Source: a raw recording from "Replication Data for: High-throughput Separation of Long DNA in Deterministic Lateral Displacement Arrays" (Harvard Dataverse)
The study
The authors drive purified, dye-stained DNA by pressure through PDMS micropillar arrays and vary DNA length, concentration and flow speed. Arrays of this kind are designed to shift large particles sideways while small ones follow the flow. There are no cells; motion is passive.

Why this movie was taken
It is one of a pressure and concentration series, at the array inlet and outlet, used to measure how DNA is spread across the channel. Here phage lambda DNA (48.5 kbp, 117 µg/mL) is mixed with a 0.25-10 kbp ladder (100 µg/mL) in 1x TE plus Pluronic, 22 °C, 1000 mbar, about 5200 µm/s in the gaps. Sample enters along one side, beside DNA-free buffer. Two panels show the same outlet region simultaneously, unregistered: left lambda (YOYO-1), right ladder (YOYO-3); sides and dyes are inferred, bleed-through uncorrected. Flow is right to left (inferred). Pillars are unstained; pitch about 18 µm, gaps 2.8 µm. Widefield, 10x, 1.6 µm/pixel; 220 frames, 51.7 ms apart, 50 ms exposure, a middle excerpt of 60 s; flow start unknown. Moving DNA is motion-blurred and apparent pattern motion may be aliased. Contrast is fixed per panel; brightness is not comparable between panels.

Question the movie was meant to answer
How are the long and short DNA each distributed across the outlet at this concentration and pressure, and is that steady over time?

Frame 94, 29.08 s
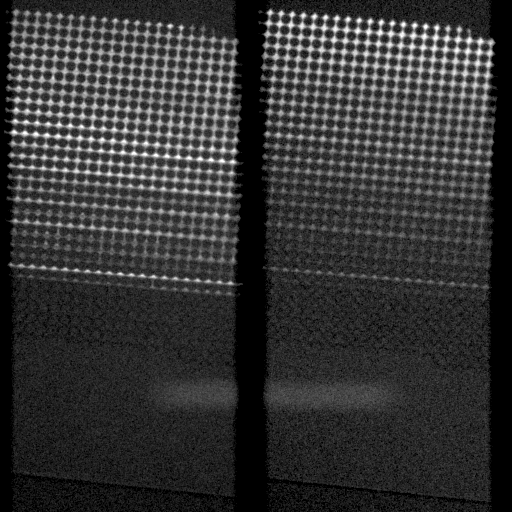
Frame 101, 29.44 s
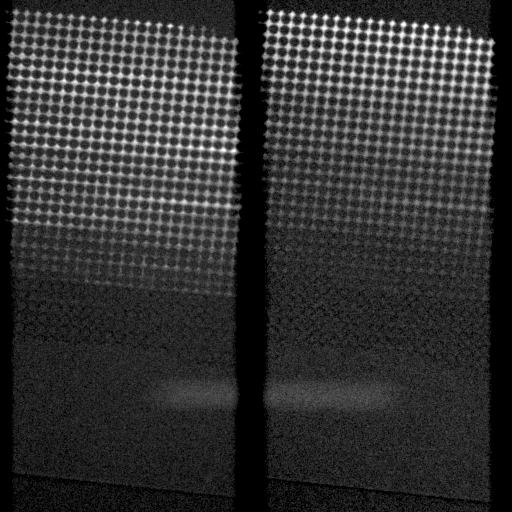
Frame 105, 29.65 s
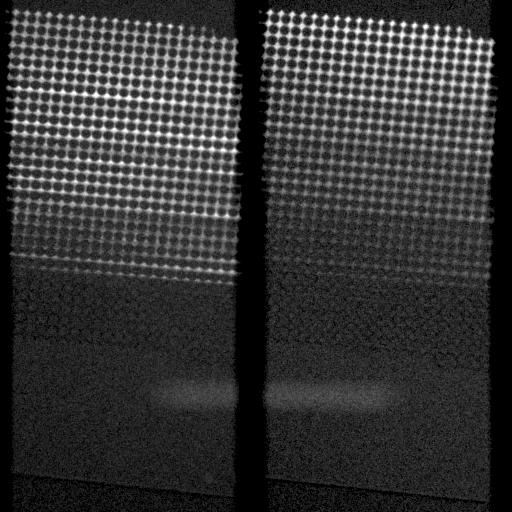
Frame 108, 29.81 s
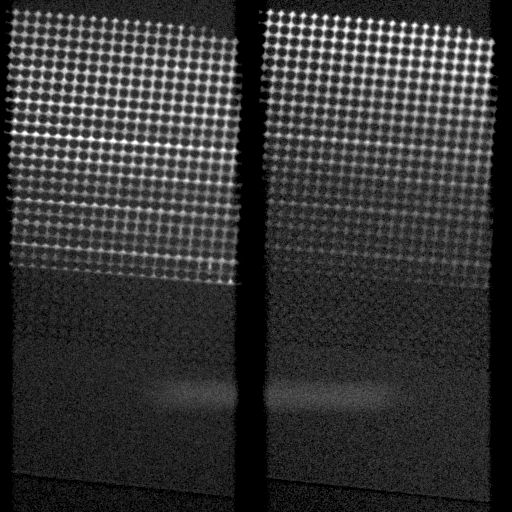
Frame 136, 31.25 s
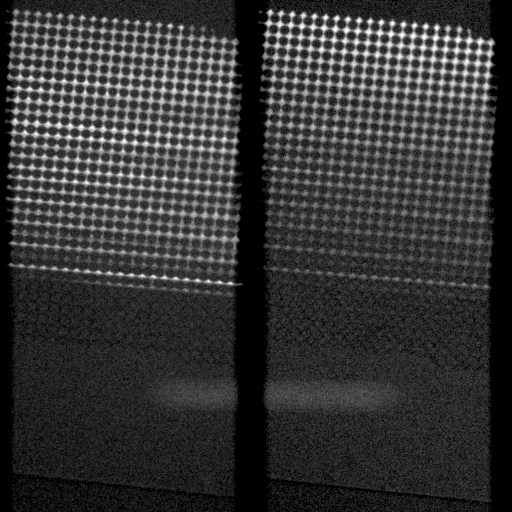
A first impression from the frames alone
Lambda piles up in one or two lanes at the buffer boundary. Seen: at 29.08, 31.25-31.36, 33.94 and 35.24 s a one- or two-row edge lane is far brighter than the rows just inside it and comparable to the heaviest interior lanes, with near-empty buffer outside. Established: diffusion or simple dispersion would smooth the boundary rather than create a local maximum. Inference: coils may be focused at the sample-buffer interface, because a displaced coil leaving the crowded stream changes effective size or stops displacing, or because elastic stress and viscosity gradients drive it there. Bundles peeled off an upstream wave are another possibility.

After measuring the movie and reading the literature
Long DNA bunches near the stream's displaced edge
When crowded long DNA is pushed fast through a forest of tiny pillars, some of it runs in intermittent bright streams near the outer edge of the sample; at moderate speed these are narrow bursts, at higher speed a real pile-up, and the authors' mention of an 'additional peak' in a figure caption is probably the same thing.

Tests that could decide the cause could not be run: no inlet, dilute, upstream or second-device view was on offer. What follows is about what is seen at one outlet, in five recordings.

A long molecule that keeps bumping stays in its pillar lane and is carried sideways, while short DNA follows the flow. The first reader saw one or two bright lanes at the buffer edge and proposed focusing at the interface.

The lanes are there in 5 of 5 cited frames, and by peak brightness in 78 of 220 frames against 0-2 in interior controls. By amount the claim shrinks: only 8 of 220 frames show a strong excess (controls 0), and a mild excess is as common in interior lanes 5-10 as at the edge (70 and 78 of 220). The cited frames carry 51-65% of the heaviest interior lane, and the averaged excess of lane 23 over 22 is 1.03-1.05. At 1000 mbar these are narrow, bright, intermittent bursts rather than a standing pile-up.

At higher pressure the amount does rise. Strong integrated excess appears in 13 of 220 frames at 2000 mbar and 43 of 220 at 3000, with 0 in controls; at 3000 lanes 19-21 exceed the plateau by 1.07 (1.04-1.10). At 10 mbar it is 0 of 220 and at 230 µg/mL 1 of 220.

Interface focusing is not favoured. At 3000 mbar the maximum lies two lanes inside the edge and lanes 22-24 are never maximal; at 1000 mbar inner lanes change by only 0.93-1.08 when lane 23 changes fourfold. At 2000 and 3000 mbar neighbours do co-vary weakly, so packets are not fully independent there. The ratio is constant along the field: the pile-up forms upstream.

The same lanes are preferred in 3 of 3 high-pressure movies (r 0.69-0.88; at most 0.59 after lane shifts) and not at 10 mbar. A fixed feature of this device is the likely reason; self-organised lanes are untested.

The best account, about 60%, is strongly displaced DNA moving in lane-held packets near the limit of displacement, with a device bias. Clusters, entanglement and elastic instability are the authors' proposals and are not tested here. The absence at 230 µg/mL counts against them unless the device differs.

The nearest known result is the source paper: its Fig 3B caption reports an additional peak for 117 µg/mL lambda at 8.4 and 17 mm/s. The figure could not be viewed, so the match in position is inferred. What is left is the time- and lane-resolved form of that peak, seen in one device. Exposure smear and an 11 s excerpt limit statements on packet length and steadiness.

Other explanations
1. Focusing at the sample-buffer interface (first reader): coil size change, viscosity or elastic-stress gradient. For: sharp outer edge, growth with speed. Against: at 3000 mbar the maximum is at lanes 19-21 with lanes 22-23 still occupied and never maximal (0/220 for lanes 22-24); at 230 µg/mL only 2/220 frames; at 1000 mbar inner lanes do not drop when the edge brightens (0.93-1.08). Not excluded upstream. About 15%.

2. Device geometry alone: a defect or partly blocked gap feeding certain lanes. For: same lanes in 3 of 3 high-pressure movies (r 0.69-0.88). Against: no such pattern at 10 mbar (r -0.28 to -0.44), though slow diffusion could hide it; the strongest edge lane moves from 23 at 1000 mbar to 19-21 at 3000. About 18% as sole cause; likely a contributor.

3. Chance interior-type stripes seen on a dim background. For: at 1000 mbar the mild integrated excess is as common in lanes 5-10 (70/220) as at the edge (78/220). Against: strong integrated excess 8/220 versus 0/220, and 13 and 43 versus 0 at 2000 and 3000. About 5% overall, a real part of the impression at 1000 mbar.

4. Artefact. Averaging along the lanes cannot make single-lane maxima and the raw frames show them; the excerpt covers 11.3 of 60 s, so long-term steadiness is unknown; 50 ms exposure smears packets along the flow into continuous lines, so their length is not measured. Fixed contrast and gamma raise apparent brightness but the linearised signal keeps the feature. Widefield summation over depth hides where in height the DNA runs. About 2%.

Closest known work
Nearest: PMC9611613 (source, opened). Same: device type, lambda at 117 µg/mL, an additional outlet peak at 8.4 and 17 mm/s. Differs: averaged over several experiments, lambda apparently alone, buffer may differ (C/C* 1.4 there, 2.6 here), not lane- or time-resolved. What is left as new: the peak is carried by single lanes in bursts, and the same lanes recur in three movies.
PMC10893274 (opened, passages): DNA waves in quadratic, hexagonal and disordered arrays; waves interfere with DLD and are highly sensitive to array disorder. Differs: other arrays; no edge lanes in the passages read.
PMC10603618 (opened, passages): pillar symmetry alters the waves. Differs: no edge peak in the passages read.
PMC5827740 (opened, passages): viscoelastic fluid shifts DLD critical size for particles. Differs: particles, not a DNA stream.
PMC11506467 (not opened): DLD wall design; not a sample-buffer edge.

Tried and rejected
Integrated instead of peak signal: cut strong edge frames at 1000 mbar from 78/220 to 8/220; claim reduced accordingly. Along-field thirds: edge ratios constant (1.05, 1.03, 1.05), so no growth within view. Edge fed by inner lanes: no anticorrelation at 1000 mbar; weak positive co-variation at 2000 and 3000, which limits the 'independent packets' reading. Ladder co-accumulation: ladder/lambda slope 0.24-0.30 at edge lanes against 0.06-0.08 for two very bright left-panel streaks, but 0.35 for a faint one at 3000 mbar; dye exchange possible; not claimed. Periodicity: no dominant frequency common to pressures, aliasing possible. 'Outermost occupied lane' statistic: threshold-dependent and fails at 3000 mbar; replaced by fixed lanes. Lane ratios for lanes 23-24 are inflated by the steep fall and not used for the comb.

